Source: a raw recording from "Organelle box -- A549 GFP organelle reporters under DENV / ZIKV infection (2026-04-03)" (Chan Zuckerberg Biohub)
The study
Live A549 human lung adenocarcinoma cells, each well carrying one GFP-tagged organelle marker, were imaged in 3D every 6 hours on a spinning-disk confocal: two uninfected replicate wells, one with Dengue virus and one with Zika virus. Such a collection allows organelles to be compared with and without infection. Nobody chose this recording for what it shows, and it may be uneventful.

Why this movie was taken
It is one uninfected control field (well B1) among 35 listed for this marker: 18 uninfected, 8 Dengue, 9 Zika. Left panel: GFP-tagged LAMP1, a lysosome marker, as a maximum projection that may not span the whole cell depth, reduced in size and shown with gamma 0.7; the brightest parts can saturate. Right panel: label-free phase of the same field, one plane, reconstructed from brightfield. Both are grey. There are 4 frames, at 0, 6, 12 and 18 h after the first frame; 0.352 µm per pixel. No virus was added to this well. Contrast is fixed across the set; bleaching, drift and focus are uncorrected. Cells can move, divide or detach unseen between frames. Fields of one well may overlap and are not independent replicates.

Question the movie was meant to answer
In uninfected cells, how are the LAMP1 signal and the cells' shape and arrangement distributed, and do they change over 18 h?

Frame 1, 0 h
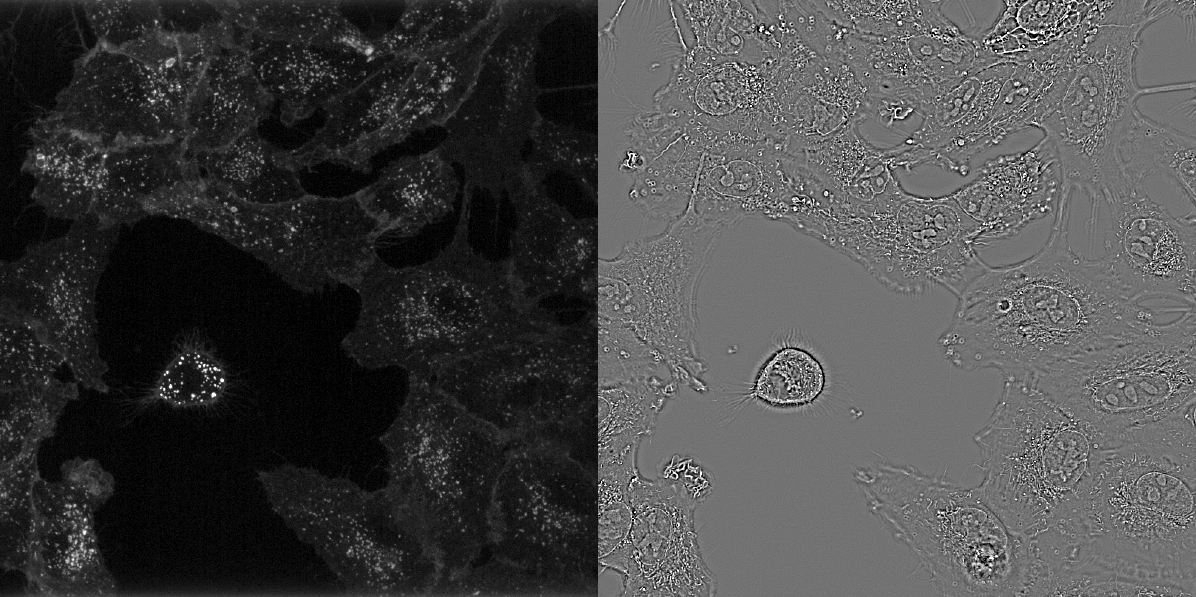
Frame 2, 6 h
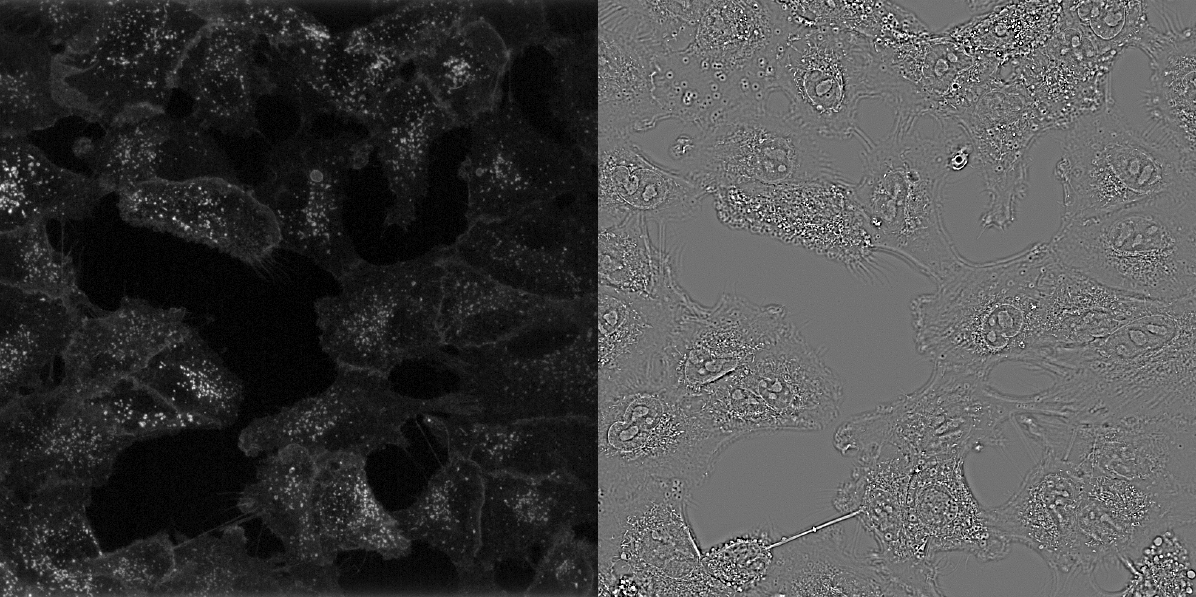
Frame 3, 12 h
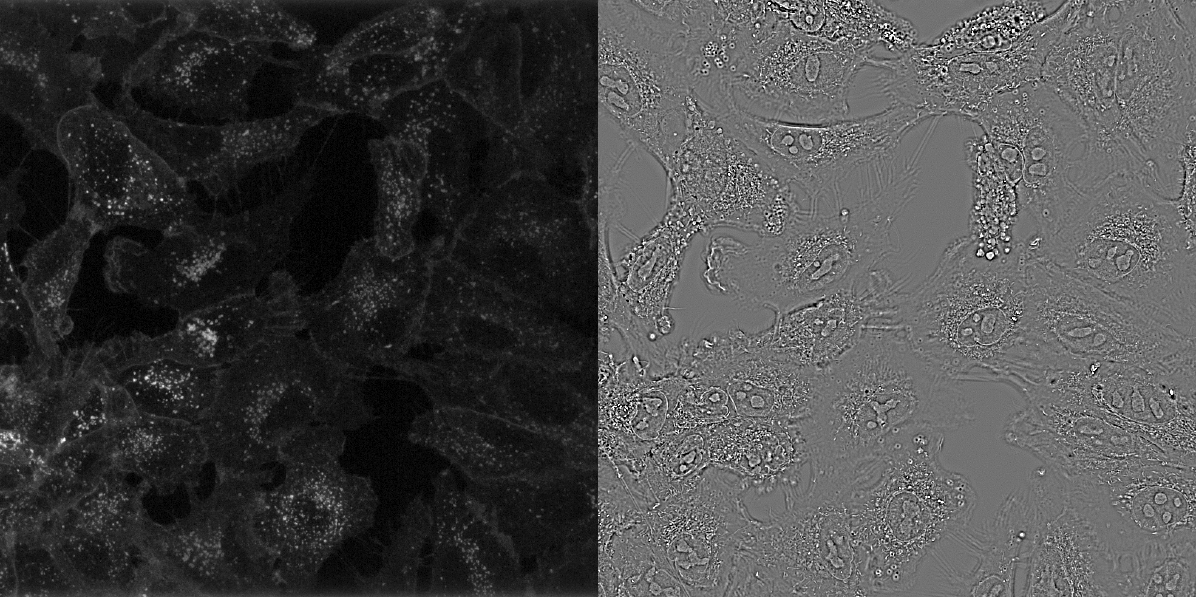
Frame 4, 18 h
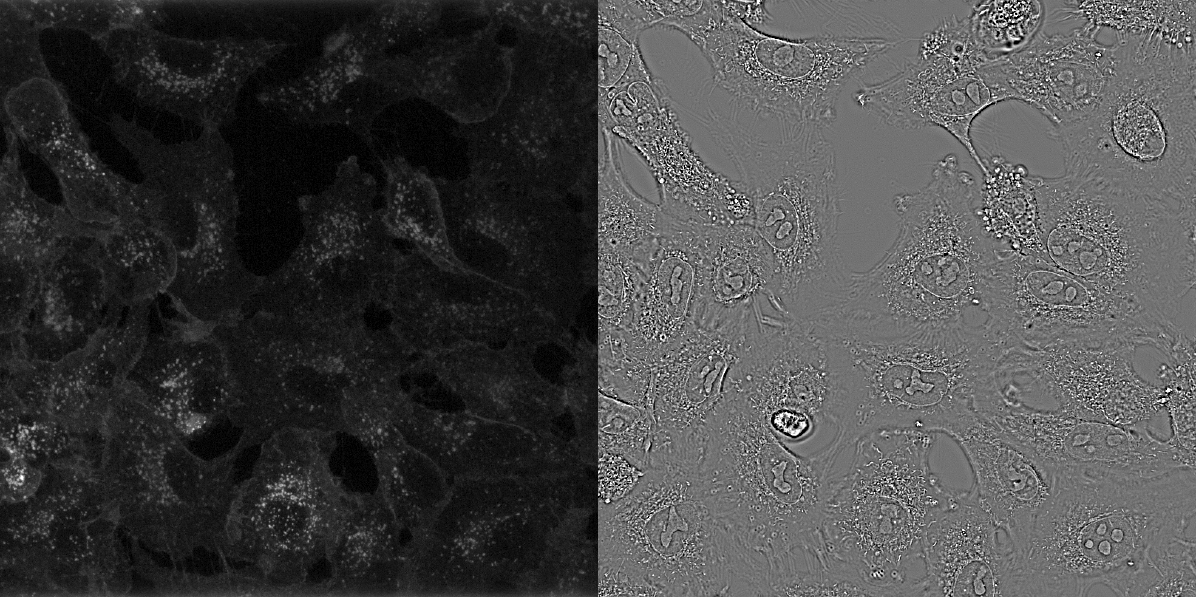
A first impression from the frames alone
Lysosomes lie between a cell's nucleus and an adjoining refractile body: possible engulfment of a dead neighbour. Frames: at 18 h the refractile body coincides with a patch of diffuse LAMP1. The flattened cell's bright puncta form a band beside its dark nuclear area that runs to this patch, and the brightest spots are at the contact. A LAMP1-dark space lies just beyond it. Known: non-professional phagocytes, including epithelial cells, can engulf dying neighbours, and phagosomes gain LAMP1 as they mature. Inference: the host's lysosomes may be gathering at or fusing with a phagosome. The diffuse LAMP1 could instead be the dying cell's own marker, with the crescent arising by chance.

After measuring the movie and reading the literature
Glowing dead-looking fragment beside a cell; engulfment unproven
In one frame of one movie, a small dense body that looks dead glows with the lysosome marker beside a living cell, but it shows no glowing shell and that cell's lysosomes are not gathered on its side, so engulfment is not shown.

What cannot be tested comes first: death, height in z and the owner of the GFP are all unresolved in this file. The finding is one event in one frame.

Epithelial cells can take up dying neighbours, and LAMP1-bearing lysosomes join the cup or vacuole. The first reader suspected this at 18 h.

The object is real. A dense refractile body about 12 um across, not seen there at earlier time points, lies against a flattened cell beside a gap. The panels are in register and a diffuse LAMP1 patch lies wholly inside its outline. A band of puncta beside the host's nucleus meets the patch. The dark space beyond is close to open substrate in grey level.

The claimed geometry does not hold. The host's lysosomes lie west to north-west of its nucleus and the body south-southwest, 56-88 degrees apart depending on the nuclear centre. The facing sector is only slightly richer in puncta than the poor sectors, although the body hides part of it. One-sided lysosomes are common: the host ranks third to sixth of 17 nuclei, so it is on the more one-sided end. The brightest spots are inside the body's outline, mostly in its far half.

A phagosome should show a LAMP1 shell. The core-to-rim ratio is 1.60 for the patch, whereas simulated shells after maximum projection give 0.72 to 0.96 and two visibly hollow cells give 0.42 and 0.55. Projection could still hide a thin or collapsed shell, and could overlay a corpse above the host on the host's own lysosomes; projection alone could therefore have produced the apparent contact.

Lysosomes were not significantly crowded round the body: 9.6 against 6.5 puncta per 1000 px, with 19% of random positions as high; none of five comparison body-frames was crowded either. That test is weak, since positions round nuclei averaged only 8.3.

Filled LAMP1 patches occur at refractile bodies in 3 of 5 other movies; the core was brighter than the rim in 4 of 5 body-frames. None had a seen shell. These were picked by eye, and only one is from an uninfected field.

The best reading is a dying cell or fragment with its own LAMP1-GFP beside a neighbour whose lysosomes are one-sided by chance (about 70%, inferred). Engulfment, complete or early, keeps about 20%. The nearest paper opened, PMC10356898, already shows LAMP1 recruited to cups in epithelial-derived cells, and the record reports nothing on this. Nothing new is established.

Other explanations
1. Complete engulfment (efferocytosis or entosis) with lysosome fusion: about 10%. For: contact, LAMP1-rich, band meets patch. Against: no shell where simulated shells give at most 0.96, body at a cell edge by a gap, no directional gathering. A digested corpse mixed with host LAMP1 could look filled, and a thin or collapsed shell would be missed.
2. Early or partial engulfment (cup) of a corpse with its own GFP: about 10%. Cannot be separated from contact in this projection.
3. Part of the host (retracting bleb or thick edge), or a small cell rounding or finishing division: about 7%. Its width of about 12 um is half that of the rounded cell at 0 h (radius 12 um) and no sister was seen.
4. Optical effect or autofluorescence of a dead cell as sole cause: about 3%. Discrete puncta argue against; autofluorescence is untested.

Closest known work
Nearest: PMC10356898 (passages read): RPE1 epithelial-derived cells take up dead material, and LAMP1-positive late endosomes/lysosomes are recruited to phagocytic cups of about 2-5 um. Same: non-professional phagocyte, LAMP1, dead material. Differs: actin-marked cups and optical sections there; no cup or shell is shown here.
PMC10787830 (passages read): entosis in hepatocellular carcinoma; LAMP1 recruited to the entotic vacuole, crescent host nucleus. Differs: full enclosure shown there.
PMC3485219 (passages read): phagosomes with apoptotic-cell models in smooth muscle cells reach lysosomes with a delay. Differs: red cell cargo, dextran label.
PMC7448217, PMC5712531 (not opened; openings): airway epithelial and other non-professional cells engulf apoptotic cells.
Left as new: nothing established.

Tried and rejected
Automatic segmentation by the dark phase rim failed (26 px fragment), so a hand-drawn polygon was used. A broad contrast detector gave 397 regions, mostly ordinary thick cells; a saturation detector gave 115 candidates, the top 24 viewed. Misregistration and clipping rejected. An earlier claim that the other5 body lay in the open was withdrawn: grey around it runs from 7 to 31 (10th to 90th percentile, median 20), so cells surround part of it. The crowding test has low power. Linking the host to a cell at 12 h was judged unreliable. Not runnable here: z-stack shell, membrane or death markers, faster sampling. Nuclei were placed by eye.

